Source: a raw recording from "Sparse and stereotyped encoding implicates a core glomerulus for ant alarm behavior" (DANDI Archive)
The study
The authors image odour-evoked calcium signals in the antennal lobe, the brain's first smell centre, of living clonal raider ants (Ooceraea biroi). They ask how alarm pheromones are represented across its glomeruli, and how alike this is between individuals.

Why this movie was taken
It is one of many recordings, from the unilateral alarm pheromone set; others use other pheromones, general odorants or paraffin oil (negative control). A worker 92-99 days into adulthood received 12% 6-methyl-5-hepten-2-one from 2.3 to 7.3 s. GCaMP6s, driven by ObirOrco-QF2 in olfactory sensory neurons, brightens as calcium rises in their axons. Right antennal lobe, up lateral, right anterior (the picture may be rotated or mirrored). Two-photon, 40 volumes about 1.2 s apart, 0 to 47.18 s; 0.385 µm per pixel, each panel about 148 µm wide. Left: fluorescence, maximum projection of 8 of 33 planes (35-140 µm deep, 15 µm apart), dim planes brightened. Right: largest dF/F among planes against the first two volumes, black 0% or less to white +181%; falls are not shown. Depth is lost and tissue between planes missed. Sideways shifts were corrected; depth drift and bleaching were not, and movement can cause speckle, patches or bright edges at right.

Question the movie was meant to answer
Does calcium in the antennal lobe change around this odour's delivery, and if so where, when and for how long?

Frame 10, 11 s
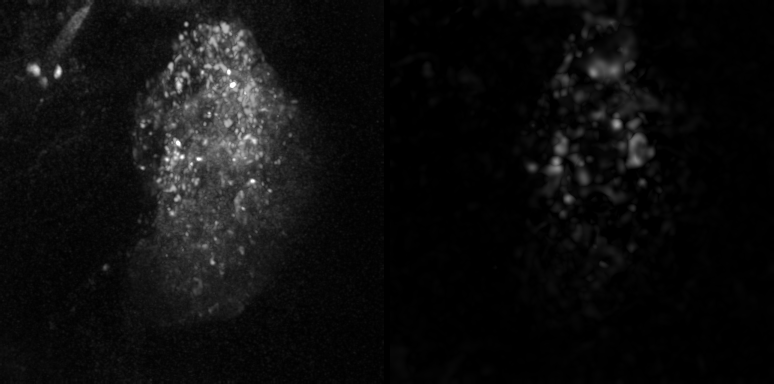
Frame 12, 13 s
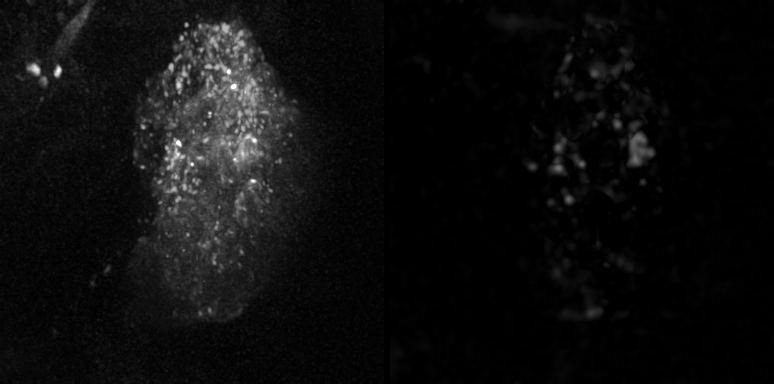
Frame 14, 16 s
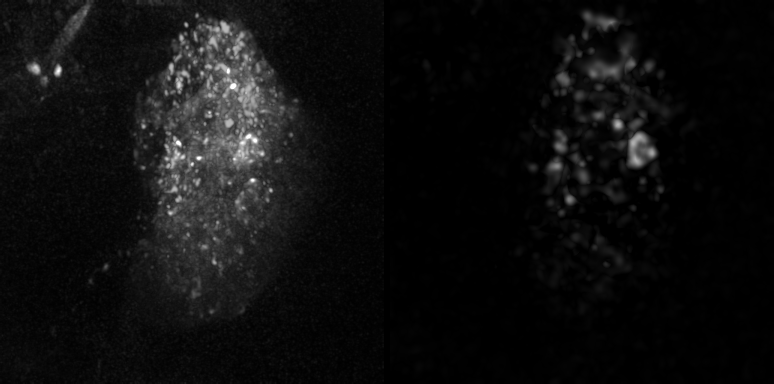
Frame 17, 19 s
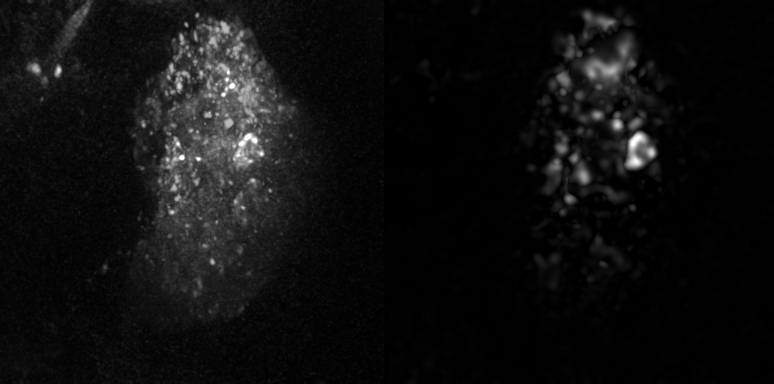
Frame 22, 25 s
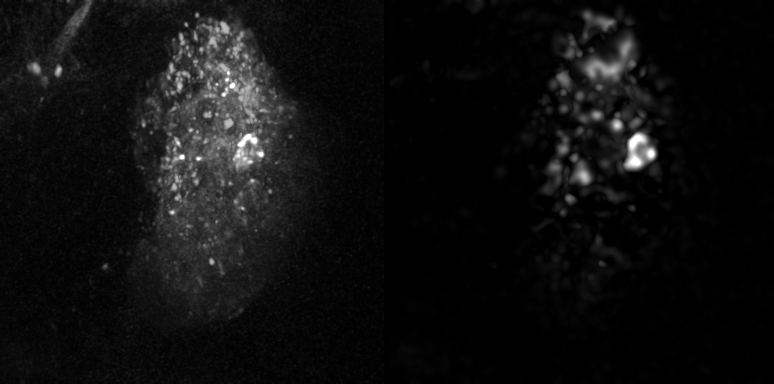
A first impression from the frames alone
One axon group seems to start loading calcium around odour offset, builds for about 18 s and holds to the end. The dF/F map shows this patch faint near 7 s, clear at 10-11 s, the strongest structure at 15 s when most other signals fade, near maximal by about 25 s, and high until a shared fall at 47 s. The matching puncta in the raw panel brighten too. GCaMP6s normally decays within seconds once firing stops, so a rise this long implies continued calcium entry, slow clearance, ketone held near the receptors, or an off-type response. Inference: it is probably calcium with a positional contribution. Prolonged loading of a single sensory axon group after a 5 s pulse could keep an alarm signal alive after the odour has gone.

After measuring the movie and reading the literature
An alarm scent keeps one glomerulus bright
In four of four recordings from three ants, a five-second puff of one alarm pheromone was followed by a slow brightening of one similarly placed cluster of smell-nerve endings, which was still bright when the 47-second recording ended; whether the nerves or lingering scent cause this is untested.

The tests that would settle the cause could not be run: no paraffin trial, odour trace, other pulse length or full volume was supplied. What can be judged is whether the brightening is real, and where and how often it occurs.

It is real and repeats in 4 of 4 movies with this odour, from three ants. In the main movie one compact patch of sensory axons leaves baseline at 9.7 s, is half-way up at 15.7 s, levels off near 22 s and keeps 93% of its rise at the end, while surrounding tissue dims. In the others 72-94% remains.

The projection could in principle have produced this. It shows 8 planes 15 um apart, and the lobe drifts in depth. Much of the remaining sparkle is such drift: ten other late spots in the main movie follow a tissue-position index at r = 0.67-0.96. I therefore compared early and late frames in which tissue around the patch looked most alike. The patch still rose 1.24-1.55-fold in all four movies, more than any of 165-191 control spots in each. Against this, in the three repeats the patch follows the drift index during the rise (r = 0.70-0.94), so their exact onsets are less secure.

Within the first ant the spot is the same after registration. Across ants the position is similar (about half-way down the lobe, on the anterior side), but identity is inferred.

One 4-methyl-3-hexanol trial in the first ant gave no rise here. The patch started bright and declined, but within the control range, so carry-over is not claimed. In that trial a neighbouring glomerulus responded, also late (8.5 s), and the laboratory's later methods place typical responses after frame 5 with a peak at frames 9-14. Delivery lag is therefore likelier than an off response. The neighbour half-fell by 17 to about 28 s depending on the measure, though 45% of its small measured rise remained at the end. This suggests, from one movie, that neither rig nor indicator forces a plateau.

Why the ketone signal persists is untested: lasting neural activity, slow calcium removal, and ketone lingering near the antenna all fit. So is any role in behaviour.

The source paper could not be opened; its title suggests the response itself is reported. The nearest paper I opened, PMC11265976, describes slower decline to another ketone in one glomerulus; prolonged receptor-axon responses are known in flies. What is left as new is the near-plateau beyond 35 s for this pheromone: a repeatable case of a known kind.

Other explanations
1. Depth drift moving a bright glomerulus into a sampled plane (7%): for, large drift, planes 15 um apart, early correlation with drift in the three repeats; against, local matched frames in 4 of 4 movies.
2. Off-type response (10%): for, onset after nominal offset in 3 of 4 movies; against, 6.0 s onset in the third ant, 8.5 s onset of another glomerulus to another odour, response window in PMC11265976.
3. Ketone held in the olfactometer or on the antenna (about 40%): for, slow rise and plateau; against, weakly, the 4-methyl-3-hexanol glomerulus in the same ant half-falls by 17 s (ratio) to about 28 s (dF/F map). But it is one movie, a different compound, and 45% of its measured rise remains at the end.
4. Persistent activity or slow calcium clearance in this neuron class (about 40%): for, one place, four repeats; against, no other odour drove this patch up, so its own kinetics cannot be compared.
5. Bleaching, saturation, display scaling (under 3%): surrounding tissue dims; saturated map pixels clip the peak.
6. Vehicle or air flow (5%): one 4-methyl-3-hexanol trial gave no rise here, though it started high; paraffin untested.

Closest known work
Nearest opened: PMC11265976, same group, line and method; in old ants the glomerulus PGb declines more slowly after 3-hexanone. Same: slow decay after a ketone in one ant glomerulus. Differs: other ketone, age comparison, still a decline. Left as new: slow build and near-plateau to 47 s after 6-methyl-5-hepten-2-one, in 4 of 4 movies.
PMC5960692 (opened): fly receptor-axon calcium includes prolonged responses (median 27% of glomeruli), but most positive responses fall rapidly and post-odour patterns are not odour-specific; here one place repeats.
PMC3499765 and PMC11449909 (search openings only): receptor-type-dependent dynamics; stimulus duration coding in moths.
PMC9941220 (opened with a word search): no mention of this ketone by that name.

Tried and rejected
Drift as the whole cause: rejected by whole-lobe and local matched frames. Low correlation with drift as a general proof: rejected, since it holds only in the main movie. Bleaching or global brightening: ring falls. Off-response reading: weakened. Slow recovery in the 4-methyl-3-hexanol trial as evidence of minutes-long carry-over: dropped, since the fall is within control range in matched frames and trial order is unknown. Isopropanol as a strict negative: dropped because of movement. Source paper at a remembered id: not open. Searches for supersustained insect odour responses: no closer match.

